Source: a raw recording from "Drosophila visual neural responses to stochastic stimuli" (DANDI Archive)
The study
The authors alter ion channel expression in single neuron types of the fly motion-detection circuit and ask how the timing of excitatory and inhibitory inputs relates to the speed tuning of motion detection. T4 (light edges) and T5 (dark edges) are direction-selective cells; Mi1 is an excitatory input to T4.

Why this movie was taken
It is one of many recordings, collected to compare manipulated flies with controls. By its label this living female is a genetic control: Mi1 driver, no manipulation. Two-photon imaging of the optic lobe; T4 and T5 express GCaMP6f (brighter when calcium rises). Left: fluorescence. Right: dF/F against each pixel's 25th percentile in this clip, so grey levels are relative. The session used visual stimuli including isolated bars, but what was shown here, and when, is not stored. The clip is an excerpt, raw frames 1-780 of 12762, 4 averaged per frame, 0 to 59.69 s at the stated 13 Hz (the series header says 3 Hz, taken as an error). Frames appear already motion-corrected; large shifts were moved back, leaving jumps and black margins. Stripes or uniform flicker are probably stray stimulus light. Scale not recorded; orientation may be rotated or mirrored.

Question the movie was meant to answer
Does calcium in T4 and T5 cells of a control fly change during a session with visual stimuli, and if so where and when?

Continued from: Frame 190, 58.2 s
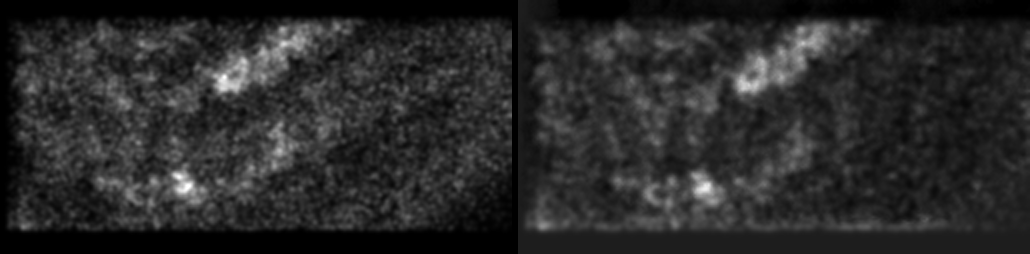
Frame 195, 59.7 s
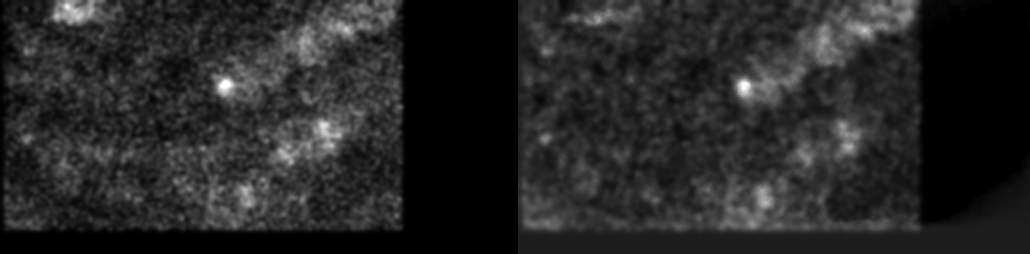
T4/T5 neurites are still active as the clip ends, and in the lower row calcium moves toward the far end, as it did from 8.6 to 10.8 s and opposite to the waves near 34 and 46 s. The spot that led this row at 58.2 s fades by 59.1 s, while GCaMP6f and dF/F strengthen in two patches farther along, which stay bright to 59.7 s. An edge crossing neighbouring columns the same way as in the earlier burst would produce this, supporting the return of one stimulus suggested at 58.2 s.

In the upper row, the clumped strip's inner end sharpens by 58.8 s into a compact spot that stays bright for about a second, probably a few strongly driven neurites; a spot at the same place glowed from about 8.9 to 10.8 s. The strip behind it dims while its outer stretch looks brighter by 59.7 s. Part of that stretch entered view with the large shift at 59.4 s, so outward spread there is uncertain.

Overall, these control T4/T5 cells show brief, local bursts separated by seconds of rest, with waves in two opposite directions and one burst repeated almost exactly. That makes visual drive very likely, although stimulus times are not available to prove it.

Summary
T4 and T5 neurons compare differently timed inputs from neighbouring columns, so a moving edge should raise calcium briefly and locally along their retinotopic neuropil. Here GCaMP6f reports short bursts separated by rest. A small transient at 1.2 s precedes a burst from 8.0 s to about 16 s. In it, a wave enters at 11.4 s from the end near the compact bright structure and reaches the far end by 14.8 s. A second wave takes the same direction at 23.4 to about 26.8 s. Two others run the opposite way, at 32.6 to 36.0 s and 44.9 to 48.3 s. A strip fires alone at 51.1 to 52.6 s. From about 57 s to the end, the burst of 8.0 to 10.8 s recurs in the same groups.

Within bursts, neurites are recruited in turn, often along two parallel rows, and most fade roughly in place within one or two seconds. Each wave crosses the field in about three seconds. This fits an edge crossing neighbouring columns, followed by calcium clearance and indicator decay. Between bursts, as at 16.9 to 23.1 s and 37.8 to 41.8 s, T4/T5 stay near rest.

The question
Mostly answered. Calcium in these control T4/T5 cells clearly changes, in local, episodic bursts along the curved band and two oblique rows. The best evidence is the four waves, the in-place decay after 14.8 and 34.2 s, and the near-exact repeat at 8 and 57 s. Visual drive is very likely: three other control flies recorded with this protocol burst at nearly the same times, and an even background, present outside the tissue too, rises and falls with the bursts as stray screen light would.

Brain movement and focus changes leave some patches uncertain, notably at 26.2 and 33.8 s. Without stimulus times, edge speed, contrast and direction in visual space cannot be read. T4 and T5 cannot be separated with certainty, and no manipulated fly is shown for comparison.

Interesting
1. Opposite waves use different layers. Along one stretch of the lower row, the waves near 12 and 24 s run just outside the resting curved band, while those near 35 and 47 s run on it. In other work T4 and T5 terminals with opposite preferred directions, front-to-back and back-to-front, fill neighbouring lobula plate layers (PMC5582866), so this may be direction selectivity seen directly. Fairly confident of the separation, moderately of its cause; a change of focal plane could contribute. Test: move edges in opposite directions while imaging with a layer marker.

2. The background light rises during the bursts at 8 to 14 and 33 to 36 s and falls around those at 23 to 28 and 46 to 50 s. The first of each pair may be light edges acting through T4 and the second dark edges acting through T5, both in the layer for that direction. Moderate confidence. Test: align to the stimulus log, or image T4 or T5 alone.

3. Large tissue shifts often accompany bursts (14.5, 24.6, 33.8, 46.5 s). The fly may move in response to stimuli, behavioural state may alter T4/T5 gain, or bright activity may mislead registration. Low confidence. Test: film behaviour, and register on a calcium-insensitive marker.

